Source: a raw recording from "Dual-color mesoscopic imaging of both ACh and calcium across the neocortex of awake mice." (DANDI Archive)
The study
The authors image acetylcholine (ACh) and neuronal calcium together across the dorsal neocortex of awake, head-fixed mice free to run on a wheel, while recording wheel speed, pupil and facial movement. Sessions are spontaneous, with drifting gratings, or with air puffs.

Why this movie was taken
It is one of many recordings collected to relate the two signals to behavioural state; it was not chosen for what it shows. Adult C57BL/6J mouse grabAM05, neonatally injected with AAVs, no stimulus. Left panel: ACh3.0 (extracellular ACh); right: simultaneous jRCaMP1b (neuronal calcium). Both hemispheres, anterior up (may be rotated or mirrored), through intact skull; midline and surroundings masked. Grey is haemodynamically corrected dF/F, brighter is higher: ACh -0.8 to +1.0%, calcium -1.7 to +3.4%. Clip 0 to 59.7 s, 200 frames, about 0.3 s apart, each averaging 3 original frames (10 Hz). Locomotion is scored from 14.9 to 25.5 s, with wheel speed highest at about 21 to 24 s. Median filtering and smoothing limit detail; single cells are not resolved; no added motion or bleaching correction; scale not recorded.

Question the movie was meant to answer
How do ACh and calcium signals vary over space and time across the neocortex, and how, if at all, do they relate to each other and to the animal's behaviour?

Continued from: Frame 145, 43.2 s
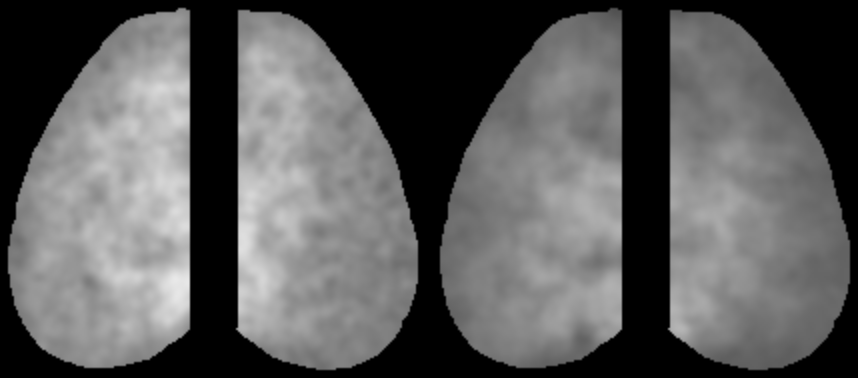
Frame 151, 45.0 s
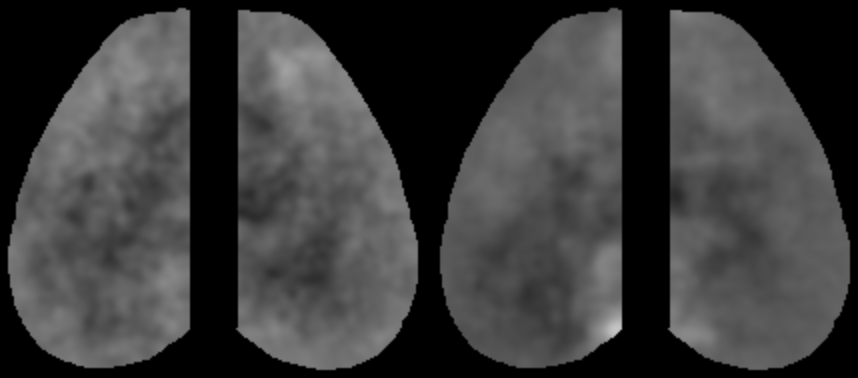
The arousal-like activation peaks and then withdraws from back to front, ending in another lull shared by both systems. ACh3.0 peaks broadly along medial cortex at 43.5 s, and neuronal calcium peaks at 43.2 to 43.5 s, at about 1.2% in parietal cortex and higher posteriorly in one hemisphere. The main peaks therefore coincide within a frame.

Acetylcholine fades first over posterior and parietal cortex by 44.1 s, yet stays raised frontally in both hemispheres through 44.4 s. Frontally projecting basal forebrain neurons probably keep releasing longer, though regional differences in clearance could contribute. Calcium dips at 43.8 s and then recovers to a second, lower peak around 44.4 s, strongest in one hemisphere, as frontal acetylcholine also ticks up, so the arousal probably fluctuates before it ends.

At 45.0 s both signals drop below baseline in parietal cortex, calcium also posteriorly in both hemispheres. Neurons may be pausing as arousal lapses, but this overlap suits delayed blood-volume change too. The posterior midline calcium patch swings from low at 43.8 s to high, opposite to nearby cortex, again suggesting artefact.

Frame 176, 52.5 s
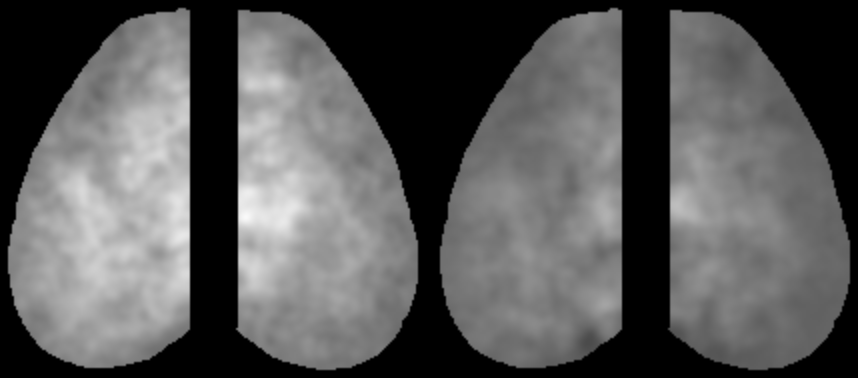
After the 45.0 s withdrawal, the cortex drifts between lulls and small events for over 6 s, then acetylcholine returns broadly without scored running. ACh3.0 is lowest at 45.3 and 48.9 s. Between these lows, at 47.7 to 48.0 s, it rises briefly by about 0.3% over parietal and posterior cortex and only to near baseline frontally, and calcium rises with it to just above baseline. Both then fall, and at 48.9 s posterior medial calcium dips by more than 1% below baseline in both hemispheres while acetylcholine is low from frontal to posterior cortex. Medial frontal acetylcholine stays low through 51.9 s, so cholinergic tone again returns unevenly.

At 49.8 s neuronal calcium jumps to about 0.7% in frontal cortex of both hemispheres and stays raised there to 50.7 s, while frontal acetylcholine remains 0.3% below baseline. Callosal or thalamic input could drive such firing without extra acetylcholine. Calcium then falls in medial parietal and posterior cortex by 51.0 to 51.3 s, perhaps a shared pause.

By 52.5 s acetylcholine is high from frontal to posterior cortex in both hemispheres, probably through broad basal forebrain recruitment during arousal or small movement. Calcium rises to between 0.3 and 0.9%. Its brightest medial parietal spot matches an ACh3.0 peak, so blood volume or motion may contribute locally.

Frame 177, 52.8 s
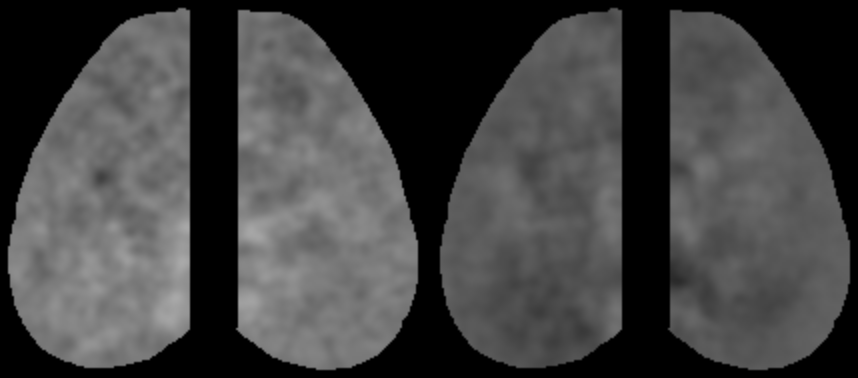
The broad acetylcholine rise is brief, and both systems withdraw in the same 0.3 s step, so this was another transient event and not the start of sustained arousal. ACh3.0 falls to around baseline over frontal and parietal cortex of both hemispheres but stays modestly raised in posterior medial cortex. Basal forebrain output to frontal areas has probably lapsed first, the reverse of the back-to-front withdrawal around 44 s, so release does not end in one fixed order.

Neuronal calcium drops from modestly raised to about baseline, and slightly below it in posterior cortex of both hemispheres, where acetylcholine is now relatively highest. Neurons there may be pausing together despite the remaining acetylcholine. However, both signals fall abruptly and together, perhaps faster than clearance and sensor decay alone would allow, and the medial parietal spot fades in both reporters. Motion or imperfect blood-volume correction may therefore have exaggerated the 52.5 s peak or this fall.

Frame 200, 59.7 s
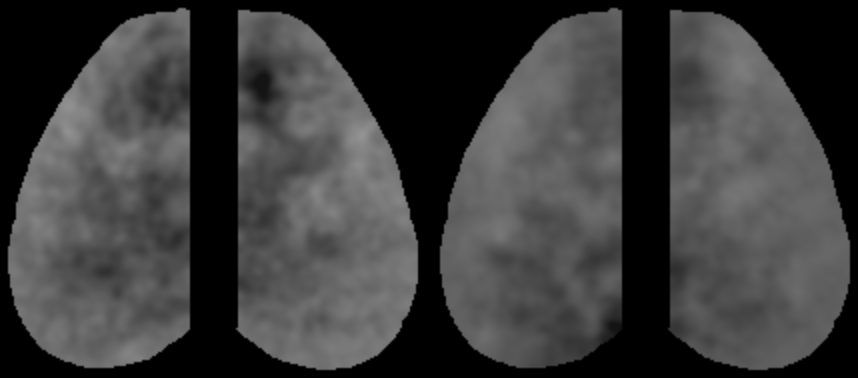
Acetylcholine and neuronal firing rise together in three further brief events, and the movie ends in a lull without scored running. Both first sink into a deep trough at 53.4 s, so the event at 52.5 s had ended. At 53.7 s frontal calcium leaps by about 1% in both hemispheres while acetylcholine is still low. Acetylcholine jumps across frontal and parietal cortex at 54.0 s, as calcium rises posteriorly too, and peaks frontally at 54.6 s, when calcium is already back near or below baseline. Frontal firing thus starts one step ahead here, though jRCaMP1b and ACh3.0 respond at different speeds.

By 55.2 s both are low. Calcium recovers to about 0.5% in parietal and posterior cortex by 56.7 s, and at 57.0 s acetylcholine reaches 0.3 to 0.4% from frontal to parietal cortex of both hemispheres. Parietal calcium is still raised then, but posterior medial calcium drops, so the two signals part there. Both fade by 57.6 s, rise weakly together over parietal cortex near 58.8 s, and by 59.7 s acetylcholine is low in medial frontal and parietal cortex and calcium mainly posteriorly, probably as basal forebrain output and cortical drive wane, though blood volume may contribute.

Across the minute, arousal probably recruits both systems in most events, but their maps and relative sizes differ. Acetylcholine pulses also occur at rest, and neither signal simply tracks wheel speed. One run cannot establish causality.

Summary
Basal forebrain axons release acetylcholine into the cortex, where it shifts neurons toward a more responsive state. ACh3.0 reports this release, and jRCaMP1b reports pooled neuronal calcium. At rest, the cortex alternated between lulls and brief activations. At 4.2 s acetylcholine pulsed for about a second, strongest frontally, with a broad calcium rise of about 1%, and at 12.0 s both rose widely. Both rose again from 14.4 s, just before running was scored, and peaked together around 16.5 to 17.1 s. During the run, acetylcholine stayed modestly raised in frontal cortex, while calcium stayed high, peaked posteriorly near 20.4 s and surged once more at 25.2 s. Frontal acetylcholine and calcium outlasted the run until about 27.3 s, then fell into a deep lull. Further pulses came near 32.7, 36.9, 43.5, 47.7, 52.5, 54.3, 57.0 and 58.8 s without scored running, each with some calcium rise, from weak to large. Fluctuating arousal probably recruits both systems, through partly separate pathways.

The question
The movie answers this partly. It shows clearly that both signals vary across regions and within a second. Acetylcholine varies most in medial frontal to parietal cortex of both hemispheres, calcium in parietal and posterior cortex, posteriorly more in one hemisphere. They are substantially coupled in time without lag at this resolution: outside the run the correlation is about 0.8 in parietal cortex and 0.6 in frontal and posterior cortex. A recording of the same mouse without any running also shows this (0.6 to 0.7). They part in size and place: calcium is high and acetylcholine low in posterior cortex at 18.6 to 20.4 s, frontal calcium rises alone at 49.8 s, and the frontal acetylcholine peak at 36.9 s meets little frontal calcium. Both are raised during the run, yet neither simply tracks speed: acetylcholine peaks while the wheel is slow, and parietal calcium holds level as speed increases about fourfold. Pupil size, available only as 3 s means, is largest late in and just after the run and shrinks into the lull, but is too coarse to test the brief pulses, and no face record is available here. Residual blood signal or motion could feed the shared component: activity-independent green fluorescence changes by about 1% at locomotion onset without correction, although ACh3.0 changed about threefold more there (PMC12119086). Causality is not tested.

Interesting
1. Frontal calcium rose in both hemispheres one step before frontal acetylcholine at 3.9 and 53.7 s, and alone at 49.8 s. Frontal firing may sometimes precede, or help to recruit, cholinergic output. Confidence is low, because most other onsets show no clear lead and the sensors differ in speed. Event-triggered averages across sessions at full frame rate, with electrical recordings, would test it.

2. Frontal acetylcholine sometimes persisted after posterior acetylcholine had faded (44.1 to 44.4 s), and it outlasted the run, but the order reversed at 52.8 s. Separate basal forebrain groups may therefore stop at different times. Confidence is moderate for the regional difference, low for its cause. Imaging their axons, and repeating with a ligand-insensitive sensor to exclude blood and motion effects, would test it.

3. Acetylcholine pulses of fairly similar size met different calcium responses: calcium rose by about 0.9% around 36.9 s but 1.9% around 43.5 s. Cortical state or thalamic drive may set the response. In mouse visual cortex, activating cholinergic axons alone did not drive local neurons but enhanced their responses to visuomotor input (PMC11281783), which fits this idea. Confidence is moderate for the mismatch, low for the explanation. Triggering basal forebrain release optogenetically at defined pupil sizes, with and without muscarinic or nicotinic blockers, would test it.

